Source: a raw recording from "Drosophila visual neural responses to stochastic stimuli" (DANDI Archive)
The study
The authors alter ion channel expression in single cell types of the fruit fly motion-detection circuit and ask how the timing of excitatory and inhibitory inputs relates to the speed tuning of the direction-selective T4 and T5 cells. T4 receives excitation from Mi1 and Tm3, and inhibition from Mi4 and CT1.

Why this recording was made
It is one of many recordings of visual responses in individual cell types, in control and manipulated flies. This female is a genetic control, going by its label Tm3_GC6f_Mi1: Mi1 driver, no manipulation. Other flies carry RNAi against the calcium channel cacophony in Mi1. Tm3 neurons in the optic lobe of the living fly express GCaMP6f (brighter when calcium rises), imaged by two-photon at 930 nm. One grey panel; scale not recorded. The clip is an excerpt (raw frames 1449-2228 of 11577), 4 raw frames averaged per frame, about 0.31 s apart, 0-59.69 s, assuming 13 Hz (a series header says 3 Hz). Stored frames appear already motion-corrected (possible black margins, jumps); 1 px smoothing, fixed contrast, no bleaching correction. The session used visual stimuli, but what was shown during this clip is not stored; stripes or uniform flicker are probably stray stimulus light.
Question: does Tm3 fluorescence change during this minute, and if so where, when, and how uniformly across the field?

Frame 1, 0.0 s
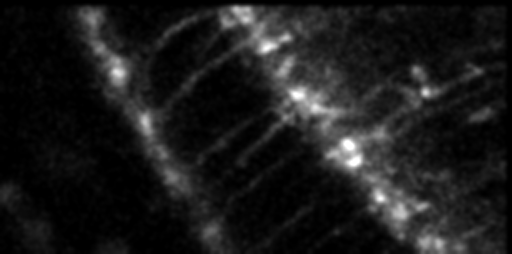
Tm3 neurons carry brightness increments through the columns of the fly medulla. From other work, photoreceptors drive L1, whose output inverts the sign so that Tm3 depolarizes to light increments; Tm3 gathers input across the outer medulla, then excites T4 dendrites in layer M10 alongside Mi1, before its axon continues to the lobula. In this control fly Mi1 is unmanipulated, so Tm3 activity serves as a baseline for animals lacking cacophony in Mi1. GCaMP6f follows calcium entering as Tm3 depolarizes.

Here Tm3 neurites cross a dark zone as thin, roughly parallel axons joining two beaded bands, the repeating columnar plan expected of the medulla. The brighter band, with branches and fine processes extending beyond it, is probably the outer-medulla arbor around M5; the narrower band is probably the M9/M10 terminals where T4 is contacted. Layers are not labelled, so this is inference from Tm3 anatomy.

At this moment the swellings are brightest, especially a pair in the presumed outer arbor, and the axons are dim. One frame cannot separate calcium from differences in reporter level, volume and focus, so brightness does not yet identify active cells. Synchronous rises across columns would suggest shared drive; isolated ones, local input.

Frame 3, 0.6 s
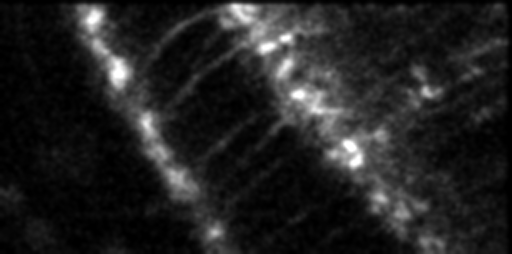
Tm3 brightens in its presumed M9/M10 terminals, but a change of plane could account for part of it, so calcium is not yet established. The terminals gain some signal by 0.3 s and much more by 0.6 s, ending about half to three quarters above the first frame in upper, middle and lower columns alike. Such a shared rise fits a light change reaching many columns at once: depolarization spreading down the axons would open voltage-gated calcium channels at the output sites, promoting transmitter release onto T4.

The rest of the cells divides along the band. The axons brighten too, by about a fifth to a half, and the upper outer arbor by about a third, while the lower arbor loses nearly a quarter and the neurites distal to it also fade. Depolarization shared by the columns should not raise one end of the arbor and lower the other. A tilted plane shifting through the medulla would, and a motion-correction strip closes over these same frames. A local calcium rise in the terminals and upper columns remains possible on top of that.

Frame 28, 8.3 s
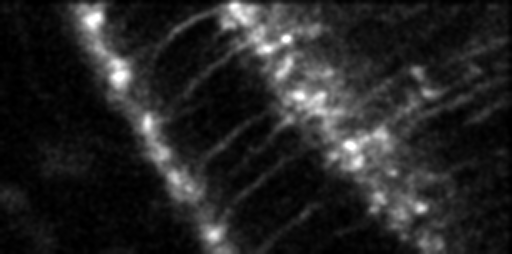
Tm3 calcium probably rises across the whole field from about 6.2 s. Before that, both layers sag: terminals in the presumed M9/M10 band and boutons of the outer arbor weaken until about 5 s. Then, between 5.8 and 6.2 s, terminals, arbor, axons and distal neurites all brighten within one frame, in upper, middle and lower columns. After a brief dip near 7 s they climb again, and by 8.3 s the terminals stand about a third to two fifths above their level at 4.9 s. The lower outer arbor, where one bouton flashes at 6.2 s, gains about half.

A rise this quick in every compartment of many columns is what depolarization by shared input would produce, either from a light increment or from a pattern covering these columns. More calcium at the terminals would increase release onto T4. Thin axons and distal neurites become easier to trace because GCaMP6f in them brightens too. The tissue also jumps near 7.1 s, briefly blurring the boutons, so movement adds to the signal without accounting for a rise that keeps the neurites' layout.

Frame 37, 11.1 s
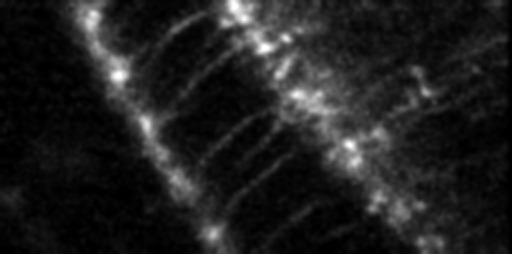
Tm3 calcium falls in all columns at the end of this interval, ending the elevated state that began near 6.2 s. From 8.3 to 10.2 s both layers hold high, peaking near 8.9 and 10.2 s. Then, by 11.1 s, the presumed M9/M10 terminals lose about a fifth of their signal in the upper and middle columns and nearly a third in the lower ones. The outer arbor loses the same proportions, and axons and distal neurites dim with it. The elevated state has lasted four to five seconds.

A matched fall in both layers over about a second fits Tm3 repolarizing as its visual drive ends, which would lower its release onto T4. Published GCaMP6f-type decay rates of 1-5 per second at 20 °C (PMC5138832) allow this speed. The boutons and axons keep their arrangement while they dim, which favours calcium over a change of plane. A lateral jitter near 9.8 s blurs the axons, but it comes before the fall and leaves both layers bright.

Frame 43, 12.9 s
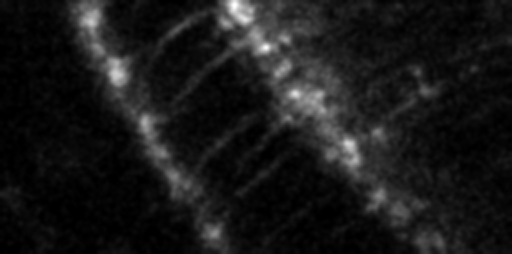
Tm3 calcium keeps falling in both layers, more slowly than at first. Between 11.1 and 12.9 s the presumed M9/M10 terminals lose another fifth to a quarter of their signal and the outer arbor a similar fraction, most in the lower columns of both. The axons and distal neurites dim alongside them. A bouton in the middle columns brightens briefly at 11.4 s, too short and isolated to count as a response.

The matched decline suggests that Tm3 is returning to a lower level of drive from the lamina. The tail is longer than GCaMP6f decay alone would need, so calcium is probably being cleared slowly, or excitation is waning gradually, in terminals and dendrites together.

Some structures also soften or change outline, including the rod-like process and a round bouton, and the tissue jitters sideways at 12.9 s. Small movements through focus therefore add to the local detail. They do not readily explain why both layers fall together.

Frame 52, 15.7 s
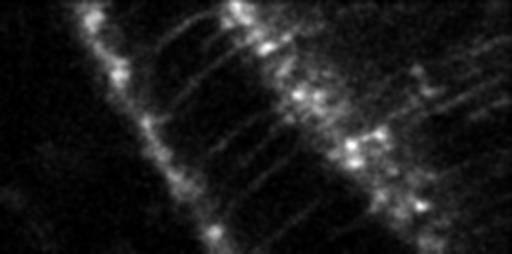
Tm3 remains in its low state, with no sustained calcium rise across columns. Both layers have stopped falling by about 13 s and then fluctuate around that level, so the cells are probably near the calcium set by their resting drive in this minute. Within it, the lower outer arbor flickers: the branch joining a lower bouton to a more distal swelling reappears by 13.5 s, weakens by 14.2-14.8 s and returns at 15.7 s, and neurites running toward the outer medulla come and go with it. The whole pattern shifts briefly at 14.8 s, so small brain movements through focus probably produce much of this local flicker.

The final step is confined to part of the cells. Between 15.4 and 15.7 s the middle and lower arbor brighten by about a fifth to a third and the nearby distal neurites by more, while the presumed terminals change by less than a tenth. Such a rise is fast enough for GCaMP6f, but a response confined to one layer is not what shared full-field drive would produce. Local calcium or movement could cause it.

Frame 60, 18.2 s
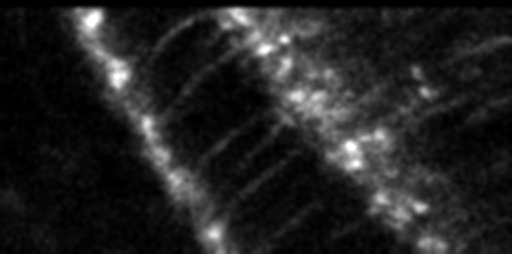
Tm3 calcium rises again across the field. The local brightening of 15.7 s is gone by 16.0-16.3 s, when both layers are low; then terminals of the presumed M9/M10 band gain about 30% in one frame at 16.6 s and keep climbing, ending about two thirds above their 16.3 s level. The outer arbor rises with them, by more than 40%, and the axons by roughly 30 to 90%. Upper, middle and lower columns all take part.

This rise begins about ten seconds after the one at 6.2 s and again reaches dendritic and output compartments together, as expected if the lamina drives many Tm3 cells at once. Depolarization carried down the axons would raise calcium at the output sites and increase release onto T4.

The brain is also moving: a blank motion-correction strip opens along one edge from about 17 s, and the boutons change shape slightly at the onset. But the signal is already rising at 16.6 s, and the neurites keep their layout as they brighten, so drift can modify the response but is unlikely to be its source.

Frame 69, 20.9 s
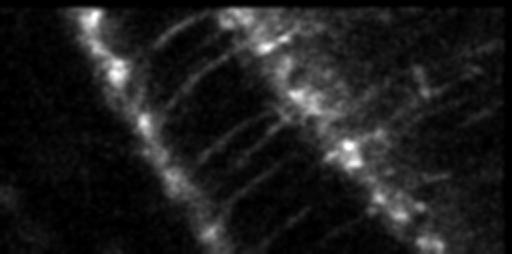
Tm3 holds its raised calcium in both layers for about two and a half seconds, then begins to lose it. Terminals of the presumed M9/M10 band stay near their 18.2 s level until 20.6 s, while the outer arbor sags slightly. Between 20.6 and 20.9 s the terminals drop about a seventh and the arbor about a tenth, in upper, middle and lower columns. The raised state has then lasted a little over four seconds since 16.6 s, much as it did after 6.2 s.

A plateau followed by a step down in every column suggests that the drive to Tm3 is sustained and then withdrawn. The terminals hold better than the arbor, which could mean that calcium is cleared more slowly at output sites or that the arbor's input adapts. A slightly different plane could also favour them.

The plane is indeed drifting: a second motion-correction strip opens from about 19.5 s and a short neurite appears distal to the lower arbor at 20.9 s. This alters local detail, such as the thinning branch to the distal swelling, on top of the shared change.

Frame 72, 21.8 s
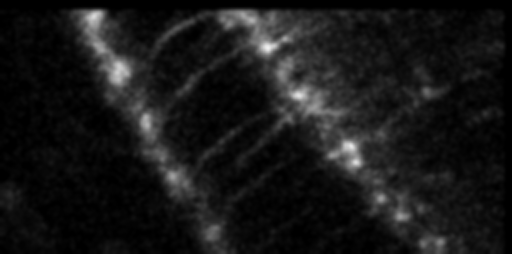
Tm3 calcium falls quickly in both layers, probably as the cells repolarize. Between 20.9 and 21.8 s the presumed M9/M10 terminals and the outer arbor each lose about another fifth of their signal, bringing the loss to nearly a third since 20.6 s. Upper, middle and lower columns all dim, the lower ones most. Axons and distal neurites weaken in every part of the field.

A synchronous drop in dendritic boutons, axons and terminals fits the end of a shared visual drive. The speed suits GCaMP6f, and it mirrors the fall between 10.2 and 11.1 s, almost exactly ten seconds earlier. Lower terminal calcium should reduce Tm3 excitation of T4.

Movement accounts for the finer differences. The uppermost axon stays traceable farther toward the inner layer while the lowest is nearly lost, and the short neurite seen at 20.9 s vanishes almost at once. With motion-correction strips present on two edges, the plane has probably shifted a little. That shift would exaggerate the loss in the lower columns, but the upper ones also fall.

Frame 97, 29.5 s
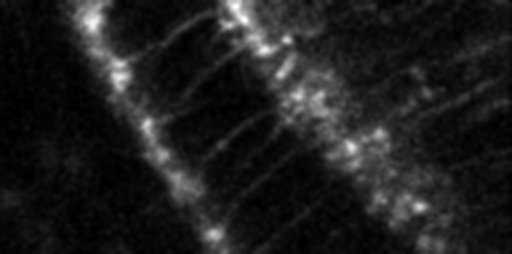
Tm3 calcium stays low for about five seconds and then rises in both layers for a third time. From 21.8 to 26.2 s the presumed M9/M10 terminals and the outer arbor fade slowly. At 26.5 s both gain about a sixth within one frame, in terminals of upper, middle and lower columns and along the arbor. By 27.1 s the terminals stand about a quarter above their 26.2 s level. They hold there, and a further brief peak comes at 29.5 s.

The onset follows those near 6.2 and 16.6 s by almost the same interval of about ten seconds. Repeated rises this evenly spaced, reaching dendrites, axons and terminals together, most simply mean that a visual stimulus is driving many Tm3 cells on a schedule, though no stimulus record confirms it.

Movement contributes more here than at the earlier onsets, because the motion-correction strips close at about 26 s. It probably explains the redrawn detail: a beaded branch to a distal swelling and the rod-like process emerge, while the lower of the paired boutons dims against its neighbours. A refocusing alone would not be expected to return on time.

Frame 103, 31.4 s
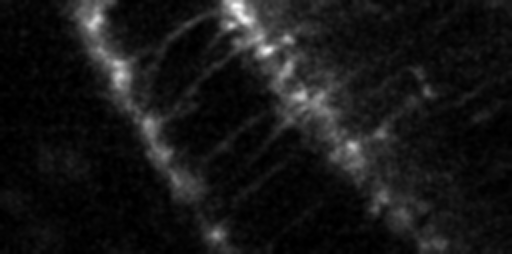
Tm3 calcium falls across both layers by 31.4 s, ending the state that began at 26.5 s. The signal first fluctuates: terminals and arbor dim by 29.8-30.2 s, recover together at 30.5 s, then decline over the next second. By 31.4 s the presumed M9/M10 terminals have lost about a quarter of their 29.5 s signal and the outer arbor nearly a third. Upper, middle and lower columns all take part, and the lower arbor and lower terminals fall furthest.

The decline comes about ten seconds after the falls near 10.8 and 20.9 s, so the pattern of four to five seconds up and five down is holding. Withdrawal of a shared excitatory drive, followed by GCaMP6f decay, fits this best. The dip and return at 30.2-30.5 s, seen in both layers, could reflect changing contrast within a stimulus or a brief movement.

The rod-like process bends and straightens over these frames, so some movement is certain. It probably deepens the loss in the lower arbor without explaining why terminals dim in step.

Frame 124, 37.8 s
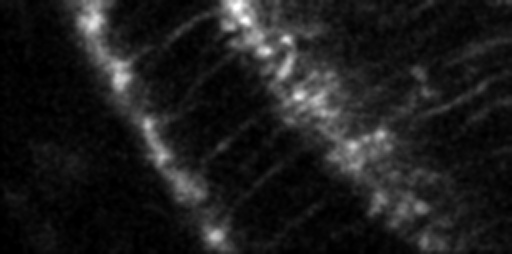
Tm3 calcium reaches a low level and then rises sharply across both layers. From 31.4 to 35.7 s the presumed M9/M10 terminals, outer arbor and axons fade slowly together. Then at 36.0 s, within a single frame, the terminals and the arbor each gain about two fifths, and the long neurites toward the outer medulla and the branch to the distal swelling reappear. Upper, middle and lower columns all brighten. By 37.8 s the terminals are nearly twice as bright as at 35.7 s.

This is the fourth onset, again about ten seconds after the one before. The abrupt shared rise fits depolarization of many Tm3 cells by a common visual drive, and fine neurites would emerge as their GCaMP6f brightens. The preceding slow fade may be calcium returning to rest with some bleaching or drift.

The brain does jump at 36.9 s, when the arbor smears and a motion-correction strip opens briefly. The signal dips slightly there. The jump comes nearly a second after the onset, so it disturbs the response rather than creating it; crisper branches afterward may still owe something to focus.

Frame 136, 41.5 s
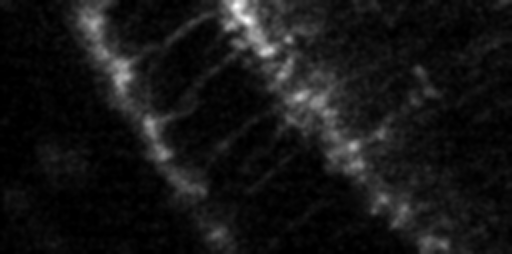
Tm3 holds its raised calcium for about three seconds and then loses it in both layers. The presumed M9/M10 terminals fluctuate a little below their 37.8 s level until 40.9 s, and the outer arbor sags further. Between 40.9 and 41.5 s the terminals lose about a quarter and the arbor about a seventh, with upper, middle and lower columns all falling. The lowest terminals drop most, by more than a third.

This fall is fast enough for GCaMP6f decay and comes ten seconds after the last one, about five seconds after the onset at 36.0 s. It is probably Tm3 repolarizing when a shared drive ends. The arbor's earlier sag, while terminals hold, suggests that dendritic calcium adapts more than terminal calcium during the drive, unless the layers differ in focus.

Movement still colours the detail. A Tm3 axon in the upper columns, faint at 37.8 s, becomes continuous with its terminal by 39.1 s, while the long neurites toward the outer medulla weaken, partly return near 40.9 s and are faint by 41.5 s.

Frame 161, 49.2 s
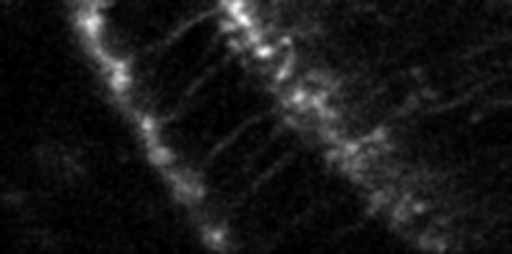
Tm3 calcium stays low until 46.2 s, then rises in both layers on the established schedule. From 41.5 s the outer arbor and presumed M9/M10 terminals fade, apart from a small bump near 42.8 s. Between 46.2 and 46.8 s the terminals and the arbor each gain nearly half, in upper, middle and lower columns; the lower arbor, its distal branch and the long neurites toward the outer medulla strengthen most.

This is the fifth onset, after 6.2, 16.6, 26.5 and 36.0 s, with gaps of 9.5 to 10.5 s. Such regularity, together with a rise across dendrites, axons and output sites, makes a repeated visual stimulus the best explanation. Brain movement has no such fixed timing in this minute.

The layers then part a little. By 49.2 s the lower arbor has lost about a quarter of its 46.8 s signal, while the terminals have gained slightly and stay bright to the end of the interval. Calcium may build up at the output sites while the arbor adapts, which would sustain release onto T4. A small inward shift of a tilted plane could add to the difference.

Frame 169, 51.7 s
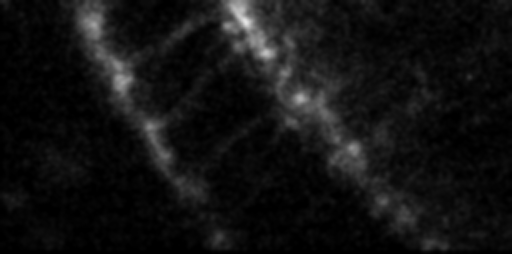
Tm3 calcium falls in both layers at the end of this interval, the fifth such fall. Until 50.8 s the presumed M9/M10 terminals hold at their raised level and the outer arbor nearly does. Between 50.8 and 51.7 s the terminals lose about a third and the arbor about a quarter. Upper, middle and lower columns all dim, and the lower terminals lose more than half.

The loss begins about five seconds after the rise at 46.5 s and ten after the previous fall, so Tm3 is probably repolarizing as a repeated drive ends. The speed suits GCaMP6f decay, and the terminals, which had held best, now fall fastest, so release onto T4 should drop with them.

Some of the detail is movement. The rod-like process nearly disappears, the branch to the distal swelling and long distal neurites fade, and a motion-correction strip starts to open along the lower edge. Dim GCaMP6f could hide thin processes on its own, but the steeper loss in the lower columns may include a shift in focus.

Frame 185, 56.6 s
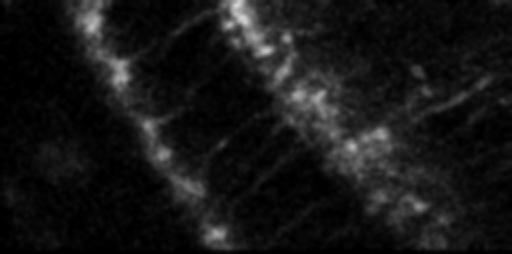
Tm3 calcium rises in both layers at 56.3 s, after about four seconds at its lowest level of the minute. In one frame the presumed M9/M10 terminals gain nearly half and the outer arbor a third, and by 56.6 s the terminals stand about 60% above their 56.0 s level. The lower terminals and lower arbor roughly double, while the uppermost arbor boutons gain only about 15%. Axons and a long neurite toward the outer medulla emerge with them.

This is the sixth onset, 9.5 to 10.5 s after the one before each time, and it is shared by dendrites, axons and output sites. A repeated visual stimulus depolarizing many Tm3 cells explains it best, although the stimulus record is missing. GCaMP6f is dim at low calcium, so the thin processes can become visible simply because calcium has risen in them.

The response grades from weak in the upper columns to strong in the lower ones. The stimulus may cover those columns more fully, or the upper boutons may carry more background signal. A slight tilt in focus could add to the gradient.

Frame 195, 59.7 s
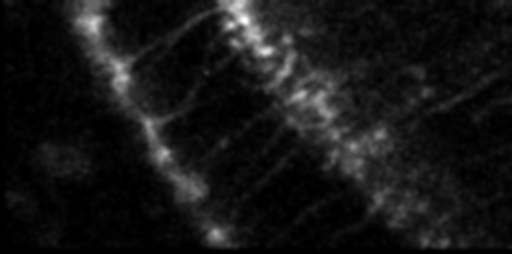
Tm3 keeps its raised calcium to the end of the clip, though it fluctuates. Both layers dim by 57.2 s and recover by 57.5 s, dip again near 58.8 s, and recover by 59.1 s. Even at its dips the terminal band stays about two fifths above its 56.0 s level. At 59.7 s the presumed M9/M10 terminals are the brightest they have been since this rise began, and the outer arbor is nearly back to its 56.6 s level. The clip ends before the fall that the ten-second pattern predicts.

Sustained calcium with dips seen in dendrites and terminals together suggests a drive that lasts several seconds and varies in strength, as a changing pattern might. Brief movements could also cause the dips.

Detail again differs between columns: two upper axons run almost unbroken to their terminals, while the lower arbor boutons remain weaker than at 56.6 s and have lost their outermost bright spot. That fits a small shift in focus, or dendritic calcium adapting while terminals stay loaded. Neither hides the shared rise, which is probably a visual response, although the stimulus itself was not recorded here.

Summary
Tm3 neurons carry brightness increments through the fly medulla. In other work their calcium rises to light, opposite in sign to L1 (PMC6845231), and they excite T4 from M9/M10. Here thin Tm3 axons join an outer arbor, probably around M5, to a band of presumed M9/M10 terminals.

Tm3 fluorescence alternates between a raised and a low state. It steps up in both layers at about 6.2, 16.6, 26.5, 36.0, 46.5 and 56.3 s and falls at about 10.8, 20.9, 31.1, 41.2 and 51.4 s, so each raised state lasts four to five seconds and the cycle repeats about every ten (assuming 13 Hz). Terminals, arbor, axons and distal neurites change together while the neurites largely keep their layout, so calcium is the best explanation. The tissue also drifts and jumps, which alters local detail, and the low-state signal in the two bands drops by about two fifths between the second and last low phases, from bleaching, drift or adaptation. The 0.6 s brightening is less clear: terminals rise while the lower arbor falls.

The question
Yes, Tm3 fluorescence changes, across the whole field and in step. During four complete cycles the presumed terminals rise by about 25 to 50% and the outer arbor by about 15 to 35% over the preceding low state. Nearly all bright parts of the cells brighten when each raised state is compared with the low states around it. The change is synchronous but not equal: lower columns gain most (terminals 28 to 85%) and upper columns less (19 to 43%).

The regular timing points to a repeated visual stimulus. Another control fly without manipulation shows the same ten-second alternation, which brain movement in separate animals would not readily produce. What was shown is not stored, so the link is inferred, and part of each amplitude may be a shift in focus.

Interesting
1. The ten-second cycle is probably a stimulus lasting about five seconds followed by about five without it. In other work, 5 s full-field flashes raise Tm3 calcium (PMC6845231), though a moving or flickering pattern would also fit. Confidence is high that the cycle is driven, low about its content. Test: align the full recording to the stimulus log.

2. Within the raised states the arbor sags while the terminals hold or climb, so the ratio of arbor to terminal signal falls each time, and lower columns respond more than upper ones. Terminal calcium may accumulate while dendritic input adapts, and the stimulus may cover some columns better; tilt in focus could mimic both. Confidence is moderate. Test: volumes of both layers with a calcium-insensitive red protein during identical stimuli.

3. Dim rounded patches lie proximal to the terminal band and stay in the same places all minute. The largest brightens in each raised state. It could be Tm3 lobula endings, off-target cells driven by the same stimulus, or scattered light from the bands; confidence is low. Test: a z-stack with neuropil staining and single-cell labelling of the driver.

